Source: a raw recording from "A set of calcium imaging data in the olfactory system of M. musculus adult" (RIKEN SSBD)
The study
In vivo two-photon GCaMP imaging of olfactory sensory neurons, their axon terminals in glomeruli, and mitral/tufted cells, comparing activity during nasal airflow (natural breathing, artificial sniffing or continuous flow) and during odors at several dilutions.

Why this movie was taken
It is one trial of a series with benzaldehyde or valeraldehyde under periodic or continuous airflow; another listed trial has the same caption. Here: valeraldehyde 1:100, continuous airflow instead of sniff pulses (both inferred from file labels; the odor itself may be pulsed). Mitral/tufted dendrites in glomeruli are inferred; the GCaMP variant is not recorded. Both panels show the same 509 x 24 µm strip, about 0.66 µm per displayed pixel. Top: gray fluorescence, fixed contrast, lightly smoothed. Bottom: dF/F against the mean of 47-52 s, 4 µm blur, offset not subtracted; black no change, red +30%, yellow +80%, white +150% or more, blue -25%, cyan -50%. 207 frames, 0.106 s apart, each the mean of 3 scans, cover 47.0-68.8 s of a 76 s recording. Odor onset, about 54 s, is estimated from sampled trials of the series, not recorded; no offset time or breathing trace is given. No motion or bleaching correction, so small shifts or drift can mimic change.

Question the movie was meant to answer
Does fluorescence in this strip change around odor delivery under continuous airflow, and if so where, when and in which direction?

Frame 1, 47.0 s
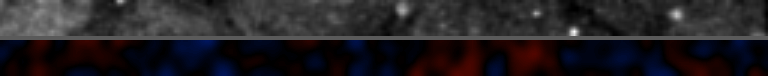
The strip probably crosses several glomeruli of the olfactory bulb, where mitral and tufted cells spread their apical dendritic tufts and receive glutamate from sensory axons. In mice, each glomerulus collects axons from neurons expressing one odorant receptor, so valeraldehyde should excite only some of them. Periglomerular and short-axon cells shape that drive, and inhibition can push mitral/tufted firing below its resting rate. GCaMP brightens as calcium enters active dendrites, so it can report a rise and, where resting activity is high enough, a fall. Sniffing normally delivers odor in pulses, and airflow alone can excite many sensory neurons mechanically. Continuous flow removes that imposed rhythm, so the trial asks what odor does to the circuit without it.

About 7 s before the estimated odor onset, the dendrites appear to be at rest under airflow. GCaMP signal is strongest in a broad patch of neuropil cut off by one end of the strip, with roughly 60 µm of it in view, and with darker gaps beyond it that may be glomerular borders or vessels; the few bright spots could be small somata or dendrites cut in cross-section. Against the baseline mean, weak rises and falls are scattered in small patches, with no whole glomerulus clearly active. Spontaneous activity, photon noise or slight movement could each produce this pattern.

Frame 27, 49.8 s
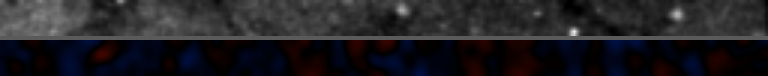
The mitral/tufted dendrites stay at rest under steady airflow, and no glomerulus switches into a sustained calcium rise or fall. Small regions of neuropil drift weakly above and below their mean and reverse within about half a second. The broadest change fills the dimmer neuropil midway along the strip: it dips by 4-6% from 47.7 to 48.0 s, then rises by about 7% across roughly 110 µm at 48.3 s and is back at its mean one frame later. A narrower rise appears near the dark gap toward the far end at 48.4 s. Filling one probable glomerulus almost edge to edge is more than the 4 µm blur alone would give photon noise, so brief spontaneous input to its tufts is possible. Slight tissue movement through the focal plane could contribute, since one small bright spot also flickers.

The brightest neuropil shows no repeating rise and fall, so these moments give no sign of a shared rhythm, though without a breathing trace a weak one cannot be excluded. All of this lies inside the reference window, so it shows how large a fluctuation the odor response must exceed.

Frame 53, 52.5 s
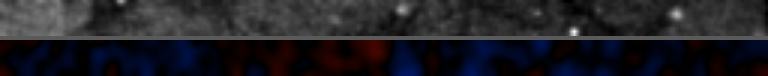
The mitral/tufted dendrites remain at rest, with no glomerulus holding a rise. The brightest neuropil stays within about 4% of its mean throughout; its widest lift, at 51.6 s, lasts a single frame and is no clearer than the earlier flickers. It is probably noise or a very brief spontaneous input to the tuft, too short to suggest synchronised dendrites.

The most coherent change is a shallow dip of about 3-6% from 51.9 to 52.1 s, which passes through parts of the neuropil next to the brightest patch, the dimmer neuropil midway and the neuropil beyond the dark gap, then reverses within 0.2 s. A momentary loss of spontaneous input or inhibition between glomeruli could do this, but a dip shared by several domains for three frames fits a small focal shift as well, even though the tissue barely moves sideways and most bright spots hold steady. These changes end before the estimated odor onset, so they belong to the resting state.

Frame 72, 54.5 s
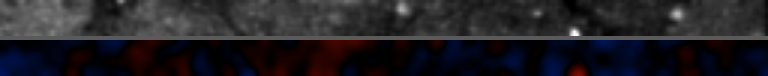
The mitral/tufted dendrites remain in their resting state up to and just past the estimated odor onset, and no glomerulus has yet entered a sustained calcium rise or fall. In the midway neuropil, the half farther from the brightest patch rises weakly, by about 5-7% over 50-100 µm, from 52.6 to 53.0 s, shrinks, and gives way to a shallow dip that is broadest at 54.1-54.2 s and largely broken up by 54.5 s. The other half, nearer the brightest neuropil, rises at 53.9-54.0 s, fades at 54.1-54.2 s and partly returns. Each change largely respects one half, so brief spontaneous input to one probable glomerulus at a time may cause it. These reversals match the earlier fluctuations, so they do not show odor-driven excitation or inhibition.

The brightest small spot brightens by about 8% at 54.5 s, possibly calcium entering a small soma or dendrite, but it sits at the strip's edge and is displaced by about 0.2 µm in the same frame, so a slight shift probably explains it. Silence so far does not mean valeraldehyde is ineffective: the onset is only estimated, and odor transport, receptor transduction and GCaMP's rise all add delay.

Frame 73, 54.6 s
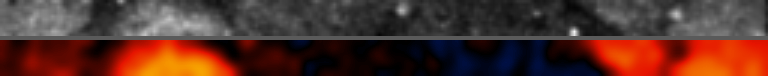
Valeraldehyde probably now drives selected glomeruli: within one 0.1 s frame, mitral/tufted dendrites shift from rest to strong calcium entry in separate places at once. One rounded domain, about 80 µm across just past the border of the brightest resting neuropil, rises to roughly 50-60% above its mean. Two domains at the far end, split by a narrow, less active gap, rise about 35-45%. This far exceeds the resting flickers, and the bright spots hold position, so movement is an unlikely cause.

Each active domain probably is a glomerulus whose receptor binds the odor, its axons releasing glutamate together onto the tufts. The near-simultaneous start suggests a shared trigger, probably odor arrival. A pressure change at valve opening could contribute, but it would not explain why benzaldehyde, in other trials of this strip, instead drives the midway neuropil most strongly. Here the neuropil midway stays near baseline, with a shallow dip too small to call inhibition. The brightest resting patch has also begun to rise, by about 12%, several times its resting fluctuation, so it may be a slower responder. The edge spot's brightening has already faded and was probably flicker.

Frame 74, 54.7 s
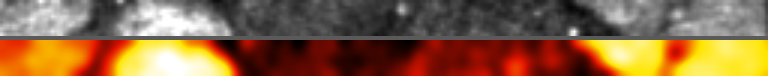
The mitral/tufted dendrites are still in the steep rising phase of the probable odor response, and the brightest resting glomerulus now clearly joins. Within 0.1 s the rounded domain more than doubles its rise, its core reaching +150%, and the two far-end domains reach about 90-115%. Calcium entry is still outpacing extrusion, as expected from continuing receptor input and dendritic spiking, though GCaMP's own rise time slows what we see.

The brightest resting neuropil climbs from about 12% to 50-65%. It trails the others by only a fraction of a frame and rises less in proportion, which could mean weaker receptor binding, slower recruitment of its tufts, or simply a higher resting signal to divide by. Borders between active domains lag, which fits separate glomerular inputs.

The neuropil midway turns from a shallow dip to a patchy weak rise of about 10-20%, which weakens any case for inhibition there. Weak input or scattered light from bright neighbours could explain it.

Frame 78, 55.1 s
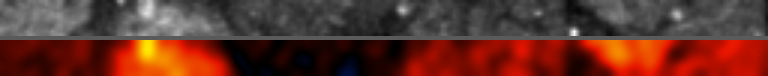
The mitral/tufted dendrites reach peak calcium at about 54.8-54.9 s and then shut down together, making this first probable odor response a burst of a few tenths of a second. The rounded glomerulus passes +150%, the brightest resting patch reaches about 75% and the far-end pair about 105-125%. By 55.1 s these fall to roughly 45%, 10% and 25-45%. A fall this steep means calcium entry has dropped sharply. Periglomerular inhibition after the first volley could do this, as could a brief odor pulse or a residual breathing rhythm. The steady bright spots argue against a focus or laser change.

Half of the midway neuropil, about 100 µm wide, rises to about 40-45% with a sharp border and keeps somewhat less than half of that, so it is probably a weakly driven glomerulus rather than scattered light. Its neighbour returns to baseline, with dips too small to call inhibition. One small spot in the rounded glomerulus stays near 75%, perhaps a soma or dendrite that clears calcium more slowly.

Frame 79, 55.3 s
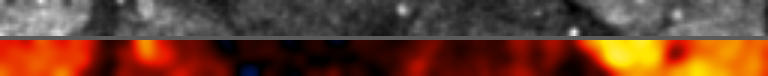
The glomeruli now fall out of step: mitral/tufted dendrites in some tufts begin a second calcium rise while others keep clearing calcium. Within one 0.1 s frame the brightest resting patch climbs from roughly 10% to 40%, and the far-end pair from 25-45% to about 85% and 55%. The rounded glomerulus, strongest in the first burst, falls from about 45% to 20%, and the weakly driven midway neuropil drops to near 10%. The slow spot in the rounded glomerulus is still decaying, at about 55%.

The leaders restart about 0.6 s after their first onset, so the earlier fall was a pause for some glomeruli rather than a lasting shutdown, and odor removal alone cannot explain it. Renewed sensory input, from a second odor pulse or a residual breathing rhythm, or rebound bursting of external tufted cells after inhibition could restart them. The rounded glomerulus may be more strongly inhibited, have adapted axons, or simply follow later. Opposite changes in neighbouring glomeruli also argue against a global brightness artefact.

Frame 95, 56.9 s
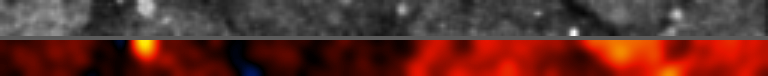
The mitral/tufted dendrites now burst rhythmically, once every 0.6 s, and the rounded glomerulus keeps up, late and weakened. The brightest resting glomerulus swings from about 10-15% up to 80-87% near 55.5, 56.1 and 56.7 s. The far-end pair reaches roughly 110-125% at the same times and never falls below about 25%, so drive persists or calcium is not fully cleared.

The rounded glomerulus fires in all three bursts, peaking one frame after the leaders at about 90%, then 50% and 50%. Its rise now trails theirs by nearly 0.2 s, although it started with them at 54.6 s. Adapting sensory axons or inhibition recruited by the leaders could weaken and delay it. Its slow spot jumps again each time, past 150%, then to about 135% and 105%, without clearing in between, which supports slow calcium clearance.

The interval equals one artificial sniff of the periodic trials in this series, so pulsed odor probably sets the pace. An airflow rhythm is less likely, since none shows before the odor. In other work, mitral/tufted cells follow 2 Hz odor pulses under near-constant flow (PMC9145232). The weak midway glomerulus mostly follows, yet stays near 20-30% at 56.9 s while the brightest resting glomerulus has fallen, so timing still differs.

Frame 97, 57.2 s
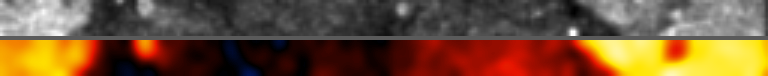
The mitral/tufted dendrites at the two ends of the strip start another burst together, so the 0.6 s rhythm continues. Within about 0.2 s the brightest resting glomerulus climbs from near 10% to 60-75%, and the far-end pair from about 25-50% to 95-115%. These glomeruli lie hundreds of micrometres apart yet begin rising in the same frame. That favours a shared external pacemaker, probably pulsing of the odor, over independent bursting in each glomerulus, although coupled bulb circuits could also synchronise them.

The rounded glomerulus stays close to baseline so far. In the last three bursts it rose nearly 0.2 s after the leaders, so it is probably still waiting its turn rather than failing. Its slow spot keeps decaying, from about 75% to 55%, without restarting yet, so it seems tied to local input.

The weak midway glomerulus drops from about 20-25% to 15% as the others rise, then recovers to about 20%. Its burst could be delayed, or inhibition from active neighbours could oppose it.

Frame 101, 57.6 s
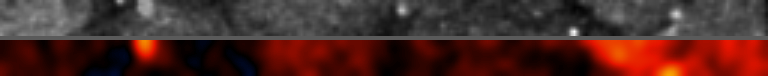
The mitral/tufted dendrites complete another burst, about 0.6 s after the last, and the rounded glomerulus again joins it late and briefly. The brightest resting glomerulus peaks near 80% at 57.3 s and falls to about 5% by 57.6 s. The far-end pair peaks in the same frame at roughly 100-120% but retains about 25-35%, so its dendrites again keep more calcium between bursts, probably through continuing drive or slower clearance.

The rounded glomerulus rises patchily to about 30-45% at 57.4 s, one frame after the leaders' peak, and is back at baseline 0.2 s afterwards. Its late, short response fits weakened input held in check by inhibition, though adaptation alone is possible. Its slow spot climbs again from about 55% to 90%, supporting shared local input.

Midway, the half nearer the far-end pair fades to about 5-10%, while the other half rises to 15-20% and holds most of that, which suggests separate weak inputs.

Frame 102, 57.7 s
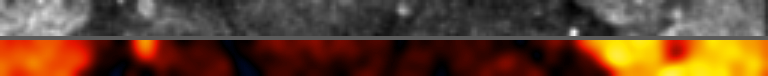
The mitral/tufted dendrites at both ends of the strip fire the next burst, again starting within the same 0.1 s frame. The brightest resting glomerulus jumps from about 5% to 40-45%, and the far-end pair from about 25-35% to 70-80%. Rising about 0.6 s after the previous onset, this burst keeps the earlier pace. The repeated joint start across hundreds of micrometres at so steady an interval still favours a shared drive, probably odor pulses, over a drifting breathing rhythm.

The rounded glomerulus stays near baseline, rising only to about 10%, but it lags in the earlier bursts, so this does not show failure. Its slow spot stays near 50-55%, with no clear new input. The midway neuropil slips to about 5-10%, so its weak drive is not joining this onset.

Within the far-end pair, a small bright structure at the gap stays near 20% while the tufts around it surge. It may be the soma of a cell outside this response, or high resting fluorescence may dilute its fractional rise.

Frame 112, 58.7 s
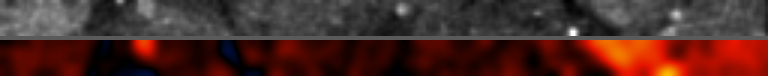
The glomeruli settle into a repeating sequence: mitral/tufted dendrites complete two more bursts, peaking near 57.9 and 58.4 s, with each glomerulus keeping its place in the order. The brightest resting glomerulus (about 75%) and the far-end pair (about 100-115%) lead. The midway half nearer that pair follows just behind and reaches 25-30% by the same peaks, so it joins each burst after the leaders have started.

The rounded glomerulus stays near 5% at 58.4 s while the leaders are already high, then rises to about 35-45% by 58.5 s. It was among the first to rise at 54.6 s, so the lag developed during the response. Adapted sensory axons reaching threshold later, or inhibition recruited by the leaders, could produce it. Its similar height in both bursts argues against progressive shutdown.

The small structure at the far-end gap also rises with each burst, to about 40%, so it is probably not outside the response, though light from neighbouring tufts could contribute.

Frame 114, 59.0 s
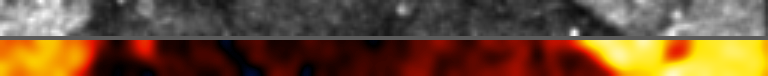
The mitral/tufted dendrites in the leading glomeruli fire another burst, so probable odor drive is still strong more than 4 s after the response began. The brightest resting glomerulus goes from roughly 10% to 25% to 60-70% over two frames, and the far-end pair from about 25-45% to 90-115%. The second step is the larger, so calcium entry is still accelerating and the peak may not be reached yet. These levels already approach earlier peaks, giving little sign of adaptation here, in contrast to the weakened rounded glomerulus.

The rounded glomerulus stays near baseline, with only a faint, passing rise to about 10%, and its slow spot eases to about 30-35%. That matches its place one frame or more behind the leaders, so failure cannot be judged yet. The midway half nearer the far-end pair begins a weak rise to about 10-15%, as expected for feeble input on the same rhythm.

The small structure at the far-end gap rises to about 35%, again following its neighbours weakly.

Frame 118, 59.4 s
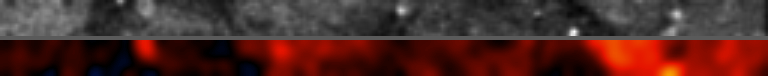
The glomeruli fire this burst as a sequence, with mitral/tufted dendrites in at least three groups peaking and clearing calcium at different phases. The brightest resting glomerulus peaks near 75% at 59.1 s, with the far-end pair still near 95-120%. By then the midway half nearer that pair has risen to 25-30%. The rounded glomerulus rises one frame behind the leaders and peaks at about 30-45% at 59.2 s, so it has not failed. Only as these fall does the other midway half reach about 20%, at 59.3 s, and it still holds part of that when the brightest resting glomerulus is near 5%.

That late phase fits the separate weak inputs suggested at 57.6 s. Its axons may reach threshold later, or its tufts may escape inhibition as the leaders quieten. In other work, mitral/tufted cells also fire at odor-dependent phases of the sniff; here the cycle they divide is probably a 0.6 s odor pulse.

The slow spot rises and decays with the rounded glomerulus, again suggesting shared input.

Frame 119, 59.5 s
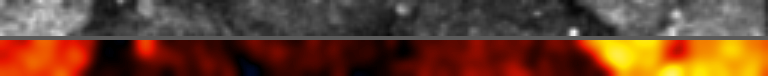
The mitral/tufted dendrites of the leading glomeruli start the next burst in the same 0.1 s frame, about 0.6 s after the previous onset, so the shared drive is still running about 5 s into the probable odor response. The brightest resting glomerulus jumps from about 5% to 35-45%, and the far-end pair from roughly 20-35% to 60-80%. All gain about 35-45 percentage points, so the far-end pair's higher level here reflects mostly calcium carried over between bursts rather than a clearly larger new influx, although differing resting fluorescence makes the comparison rough.

The late midway half falls from about 15% to 5-10% as the leaders restart. Inhibition from the leaders could end its activity, but simple clearance after a short, weak input explains it equally well. The rounded glomerulus is still near 10%, as its usual lag predicts, and its slow spot holds near 35%.

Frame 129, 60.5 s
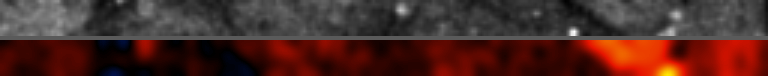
The mitral/tufted dendrites complete two more bursts, still about 0.6 s apart, so drive persists about 6 s into the probable odor response. The brightest resting glomerulus reaches about 75-80% near 59.7 and 60.2 s, then drops to about 15% and 5-10%. Its fall between 60.3 and 60.5 s is steep enough that calcium entry must nearly stop between bursts, through an input gap, inhibition or both. The far-end pair peaks at 95-110% and again retains roughly 20-45%.

The rounded glomerulus is clearly late in the second burst: near 10% at 60.2 s, it rises patchily to 35-45% by 60.3 s as the leaders begin to fall. Both midway halves strengthen with it, to 20-25%. Their preserved order favours stable input timing or inhibition over progressive failure.

The slow spot climbs with the rounded glomerulus in both bursts, from about 25% to 45-50%, so the two still share input. At the far-end gap, a neighbour of the weak structure stays near 65-70% in the troughs, possibly a soma or thicker dendrite clearing calcium slowly.

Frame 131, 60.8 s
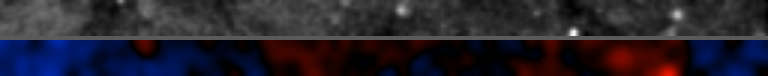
The probable odor response is breaking off: the mitral/tufted dendrites miss the burst expected near 60.7 s, and calcium in several glomeruli falls below rest. The brightest resting glomerulus drops from about 5-10% to roughly 10% below its mean by 60.8 s, and the rounded glomerulus dips by about 5%. The farther member of the far-end pair falls from about 20% to near -5%, while its partner falls from about 40% to 10%. In earlier bursts this pair kept substantial calcium in the troughs, so carried-over calcium is now clearing without renewed entry.

Odor removal probably ended the receptor drive, although one missed burst could still be a delay. Lingering periglomerular or granule-cell inhibition, or afterhyperpolarisation, could then push firing below its resting rate. The midway half nearer the rounded glomerulus stays about 4% up, and most bright spots hold steady, so a global dimming is unlikely. The slow spot decays to about 10%, and the bright structure at the far-end gap to about 25%, both still lagging the neuropil.

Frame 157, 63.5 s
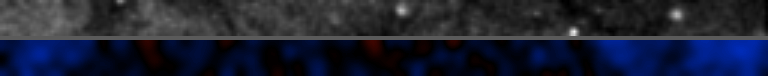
The burst train has stopped, and the mitral/tufted dendrites of the leading glomeruli settle below their resting calcium for nearly 3 s. The far-end pair, which never lost its carried-over calcium during bursting, falls by 61.2 s to about -17% in its farther member and -7% in its partner, so the missed burst was not a delay. The farther member eases only slightly, to about -13%, by 63.5 s, and its partner stays near -10%. The brightest resting glomerulus dips to about -13% at 61.0 s, recovers to about -5% near 62.5 s, then sags again to -9%.

These dendrites were probably tonically active under airflow, since calcium can drop this far only from a raised resting level. Odor removal probably ended their drive, leaving lingering inhibition, afterhyperpolarisation or depressed sensory axons to suppress them. Bleaching is unlikely: the drop is abrupt and mostly confined to responders, while midway neuropil fluctuates near baseline.

The rounded glomerulus escapes this suppression, returning to baseline by 61.1-61.2 s. Its slow spot lifts only briefly, to about 20%, then decays to about 5%, too little to claim another local burst.

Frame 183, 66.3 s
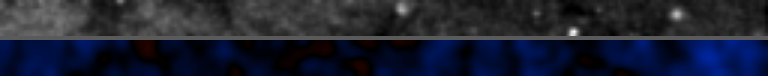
The mitral/tufted dendrites of the leading glomeruli are still below resting calcium more than 5 s after bursting stopped, with only slight, uneven recovery. The brightest resting glomerulus moves between about -3% and -11% around a mean near -7%, and the farther member of the far-end pair eases from about -13% to -10%. Its partner moves between roughly -4% and -11% without a steady trend. Such a slow return makes ordinary afterhyperpolarisation an unlikely sole cause. Desensitised sensory neurons giving less tonic drive under airflow, or prolonged inhibition, fit better.

The other glomeruli probably keep some spontaneous input. The midway half nearer the rounded glomerulus lifts by about 5% at 63.7 and 64.3 s, about 50 µm of the rounded glomerulus rises by about 6% at 64.9 s, and the other midway half rises by about 5% from 65.0 to 65.5 s. All have faded by 65.8 s, resembling the pre-odor fluctuations rather than renewed bursts. At 66.3 s that midway half dips by about 5%, also within the resting range, so it gives no evidence of bleaching.

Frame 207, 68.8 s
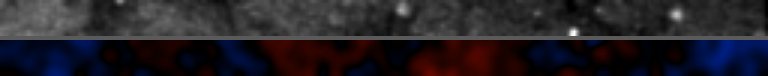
The mitral/tufted dendrites stay close to rest, and the leading glomeruli have still not fully recovered about 8 s after bursting stopped. The farther member of the far-end pair remains roughly 7-10% below its mean. The brightest resting glomerulus deepens to about -11% near 67.6 and 68.2 s before easing to about -5%, and the pair's other member reaches baseline only in the last frame, too briefly to call recovery. Reduced tonic sensory drive or prolonged inhibition still fits, now waning unevenly.

The weakly driven glomeruli instead fluctuate around rest. Part of the rounded glomerulus rises by about 5% at 66.7 s. The midway half nearest it rises by about 6% over 75 µm at 66.9 s, the other half follows at 67.1 s and again at 68.3 s, and both are up by 5-6% at 68.8 s, as in the pre-odor flickers. These returns to baseline or above leave no sign of general bleaching. A dip near 67.5-67.8 s in the midway half nearer the far-end pair spares the rounded glomerulus, so it too is probably local.

Across the trial, valeraldehyde probably drove a synchronous onset, then ordered bursts every 0.6 s under nominally continuous flow, followed by suppression mainly in the strongest sustained responders.

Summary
In the olfactory bulb, sensory axons excite mitral/tufted dendrites within glomeruli, and local interneurons shape that drive. These dendrites (an inferred identity) showed only weak, patchy calcium fluctuations under airflow until 54.5 s. At 54.6 s, probably as valeraldehyde arrived, one rounded glomerulus and two at the far end rose together. The brightest resting glomerulus began weakly in the same frame and was strong within 0.1 s, and the midway neuropil responded weakly. After a peak near 54.8-54.9 s, activity broke into ten bursts in all, one every 0.60 s, the last near 60.2-60.3 s. The brightest resting glomerulus and the far-end pair kept leading. The rounded glomerulus, strongest at first, weakened but fired in every burst, from the second one on rising 0.15-0.2 s behind the leaders. The burst expected near 60.7 s never came. The leaders then fell below rest, to about -13% in the brightest resting glomerulus and -17% in the farther far-end member, and recovered unevenly by 68.8 s. Odor removal probably ended the drive, leaving reduced tonic input or prolonged inhibition.

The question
The movie answers this clearly for where, when and direction, but only partly for cause. Fluorescence changes at 54.6 s, close to the estimated odor onset. It rises strongly in about four glomerular domains (54.7 s, against rest at 47.0 s) and weakly midway. The rises recur as bursts (onset at 59.5 s, trough at 57.6 s) until about 60.3 s. A decrease follows from 60.7-60.8 s, mainly in the leaders, with traces at 68.8 s. No convincing inhibition appears during the response, although the brightest resting glomerulus can show it: benzaldehyde lowers it by about 20% in other trials. A second valeraldehyde trial repeats the pattern, and benzaldehyde drives a different set of glomeruli most strongly, so odor identity rather than valve pressure selects them. The later dips are not general bleaching, because the brightest resting glomerulus and far-end pair stay within about 3% of rest late in the continuous-flow benzaldehyde trials. Odor times and breathing are still unrecorded.

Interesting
1. Bursts recur every 0.60 s under nominally continuous flow, with distant leaders starting in the same frame. That equals the artificial sniff period of the periodic trials, and the other continuous-flow trials repeat it. In periodic trials airflow alone modulates the brightest resting glomerulus at this period by 15-26%; here no such rhythm shows before or after the odor. Pulsed odor is therefore the likely pacemaker, and free breathing or intrinsic bulb bursting less likely. In other work, mitral/tufted cells follow odor pulses at 2-20 Hz under near-constant flow (PMC9145232). Record nasal odor concentration and pressure, and vary the pulse rate.

2. The rounded glomerulus goes from strongest and among the first to weaker and late. Its sensory axons may adapt, as suggested for longer odor exposures (PMC4585128), or inhibition from the leaders may delay it. I am confident of the weakening and of the lag, which appears by the second burst and also in the second valeraldehyde trial. Under periodic flow its bursts stay larger and peak with the leaders, so the flow pattern matters. Image axon terminals and dendrites together at a faster rate, with and without GABA receptor blockade.

3. The strongest sustained responders stay below rest for seconds afterwards, while the rounded glomerulus returns to baseline by 61.1-61.2 s. The second valeraldehyde trial repeats this. Sustained drive alone does not explain it: under benzaldehyde and continuous flow, one midway half bursts to the display limit throughout yet settles within 3% of rest, the other stays elevated, and the rounded glomerulus falls by about 25%. Suppression therefore depends on the odor and glomerulus, through receptor desensitisation or specific inhibition. I am sure of the dip and unsure of its mechanism. Repeat with varied durations and dilutions, blank trials and axon imaging.

